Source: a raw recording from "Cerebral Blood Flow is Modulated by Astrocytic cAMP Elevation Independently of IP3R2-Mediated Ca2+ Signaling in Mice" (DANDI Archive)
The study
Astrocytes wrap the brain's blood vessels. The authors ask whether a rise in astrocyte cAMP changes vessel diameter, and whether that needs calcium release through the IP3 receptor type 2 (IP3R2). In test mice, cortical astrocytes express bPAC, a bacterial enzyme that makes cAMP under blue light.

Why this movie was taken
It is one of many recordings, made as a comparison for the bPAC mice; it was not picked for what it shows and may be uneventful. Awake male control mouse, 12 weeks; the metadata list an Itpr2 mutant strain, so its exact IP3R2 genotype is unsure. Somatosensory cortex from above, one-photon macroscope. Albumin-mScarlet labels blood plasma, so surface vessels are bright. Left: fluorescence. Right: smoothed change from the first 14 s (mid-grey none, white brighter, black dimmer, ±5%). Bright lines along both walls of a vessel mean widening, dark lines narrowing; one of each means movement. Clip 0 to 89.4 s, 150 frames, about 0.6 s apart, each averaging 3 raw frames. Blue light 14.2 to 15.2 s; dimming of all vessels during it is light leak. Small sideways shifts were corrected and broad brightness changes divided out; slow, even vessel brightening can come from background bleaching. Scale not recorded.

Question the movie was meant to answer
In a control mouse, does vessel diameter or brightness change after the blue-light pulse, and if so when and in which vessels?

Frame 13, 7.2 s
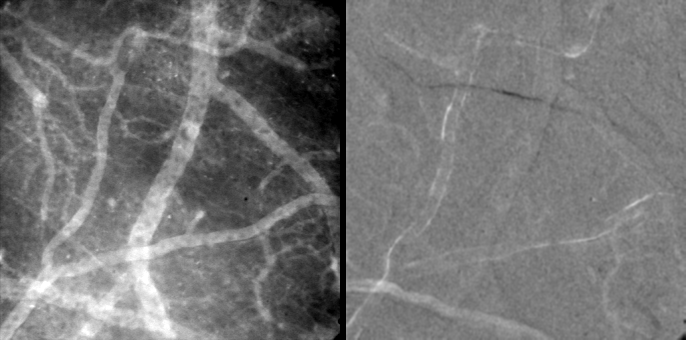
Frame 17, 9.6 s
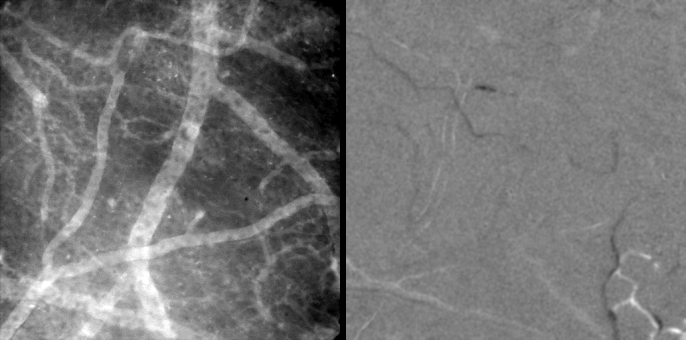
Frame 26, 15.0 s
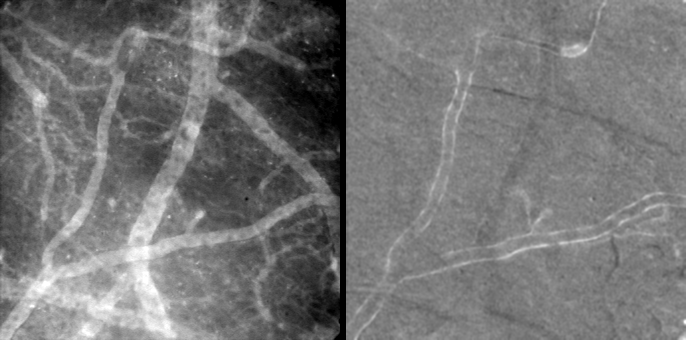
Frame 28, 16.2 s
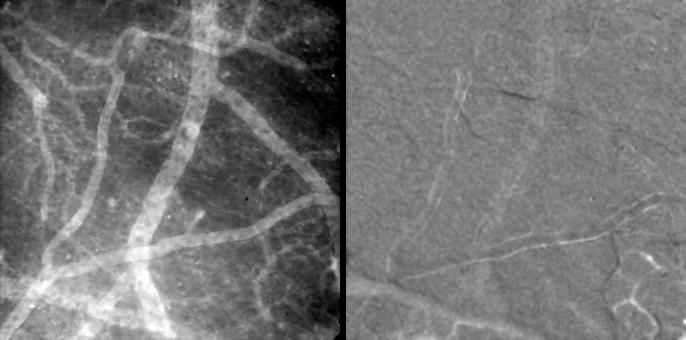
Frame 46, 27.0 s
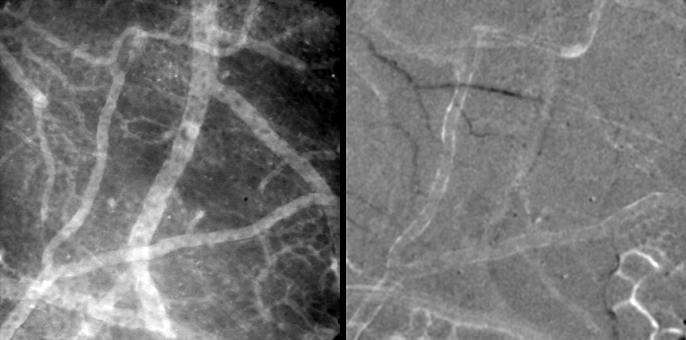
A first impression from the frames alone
The pulse-time arterial dilation differs in kind from the spontaneous ones: brief, strongest in the crossing branch, and without the one-sided vein edge. Seen: at 15.0 s clean paired wall lines run along both branches and light up twigs of the crossing branch. The earlier measurements give a peak at 15.6 s (about 12% left, 14% crossing), with most of it lost by 16.2 to 17.4 s. It is the shortest large swing and the only one larger in the crossing branch. At 7.2, 27.0, 27.6, 44.4 and 45.6 s the central vein carries a dark line along one wall, a displacement sign. At 15.0 and 16.2 s I see no clear line of that kind, only leak dimming and then faint even brightening. Inference: the spontaneous swings may accompany body movement that shifts the tissue, while this one may have another trigger, such as visual arousal or direct relaxation of smooth muscle by blue light. It is one pulse, so coincidence with a spontaneous swing remains possible, and leak could hide a thin vein edge. It matters because a bPAC-independent light response would sit under the test data.

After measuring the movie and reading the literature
Brief artery widening at light pulse, perhaps startle
In one control mouse without the light-driven enzyme, surface arteries widened by about 10 to 12% for just over a second when a blue light flashed; this may be the awake mouse noticing the flash, a response already published for control mice, but chance is not excluded.

The first reader saw a short arterial dilation at the blue flash in a control mouse and thought it differed in kind from the spontaneous swings.

What went against that comes first. The form did not repeat in 2 of 2 other responding controls: the 382 event lasts 2.0 s, within its own range (1.6-2.8 s), and the 379 event 7.9 s, longer than its other swings. The same mouse at another field, 388, shows no response. In the two control movies that are independent and quiet before the pulse, the pulse-time excess reached p<0.05 in 1 of 18 window choices. Tests that would name the cause (sham flash, shielded eyes, other colour, repeat pulses, behaviour) cannot be run on these clips.

The event itself is real. Arteries go from below baseline at 14.4 s to peaks near 15.0-15.6 s: left branch +10.3%, crossing branch +12.1%, top artery +10.0%, with veins within 1%. Three-frame averaging and leak could blur timing but not widen arteries alone. Against 4 other swings it is the shortest in both main branches, though not in the proximal crossing segment. Its crossing-to-left ratio is the highest of five, but the interval includes 1 and the rise from local baseline is equal in both branches. The central vein shifts 0.15-0.25 px at the other four and not at the pulse; allowing for artery width this is about 2 standard deviations, or 1.7 with both branches. Sideways shifts had been removed from the clip, so this feature is the least secure, and body movement is untested.

Is it linked to the light? Pooled over 4 controls, arterial steps exceed sham times in all 18 window choices (p up to 0.017). Without the discovery movie, 16 of 18 hold (p=0.005-0.07), but that leans on 379, where widening began before the flash. The bPAC mice 366 and 362 cannot speak to a bPAC-independent effect. A light-linked response is more likely than not, no more.

If it is light-linked, visual arousal is the leading cause, since it would vary and sometimes fail. Direct photodilation (PMC5290324, opened) remains possible; beam power and position are unknown. Coincidence is a serious rival at about a third.

The nearest paper opened, PMC10487464, used the same label and preparation in awake mice, found 17.9% arteriole dilation in controls after a blue flash, and suggested startle. What is left as new is one event's shape, which did not repeat. The source paper could not be opened; the record lists startle as a comparison.

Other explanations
1. Coincidence with a spontaneous dilation (about 32%). For: 4 other large swings in 89 s; the clean independent controls do not settle it; 379 is partly coincidence. Against: in 386 sham steps match the pulse 0-10% of the time by window, and controls pooled show an excess.
2. Direct photodilation of smooth muscle (about 13%). For: blue light dilates arteries, not veins, in naive mice (PMC5290324). Against: absent in 388; power and beam position unknown; the leak looks roughly even (contrast 0.95-0.99 at 14.4 s), with no sign of a beam on the crossing branch, though leak is a poor beam map.
3. Leak, focus, averaging or registration artefact (under 5%). Averaging 3 raw frames blurs timing and can alter a half-width by about a frame, but cannot create arterial widening with steady veins. The change panel's baseline includes the 7-9 s swing; widths were taken from the fluorescence panel instead. Removing sideways shifts from the clip could hide or leave vein-edge shifts, so the shift-free feature is the part most open to processing. The one-pulse excerpt prevents testing repeats.
4. Vein edge as a sign of a different trigger: weak. The shift follows left-artery width at zero lag in the other swings, which fits pushing by arteries as well as body movement; no whole-field residual shift above 0.13 px at any event.

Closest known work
PMC10487464 (opened), the nearest. Same: albumin-mScarlet, thinned skull, awake control mice, macroscope, blue flash, arteriole dilation (17.9 +/- 1.2% maximum within 10 s; 14 arterioles, 5 mice); authors suggest visual sensing and startle and say direct light cannot be excluded. Differs: 3 s light at 3 mW, longer response. Left as new: only the comparison of one flash event with 4 spontaneous swings by length, branch ratio and vein shift, which did not repeat.
PMC5290324 (opened): light dilates arterioles, not veins, in naive mice (14 +/- 9% to a 100 ms 5 mW pulse). Differs: anaesthetised, fibre, cranial window.
PMC8802326 (abstract only): body and facial movements drive spontaneous haemodynamic swings in awake mice.

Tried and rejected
Saturation (0.2%) and duplicate frames: none of note. Leak: FWHM tolerates even added light, veins steady. Tile displacement, with a 0.2 px positive control recovered as 0.21: no whole-field shift separates the pulse from other events; local residual at the pulse (0.15 px) is near that at 28 s (0.17). Branch ratio in 382 (0.43 at pulse, 0.55 at 80 s) and 379 (1.2 against 1.03): no consistent signature, but these are segments of one artery, so a weak test. Window choice: 18 variants; the pooled four-control excess held in all, the two clean independent controls in 1. Sham frames overlap in time, so p values are approximate. The 362 vein trace failed and was dropped. In 388 the upper artery is noisy and a small response could be missed. My first draft gave 382 as about 3 s; measured half-width is 2.0 s.

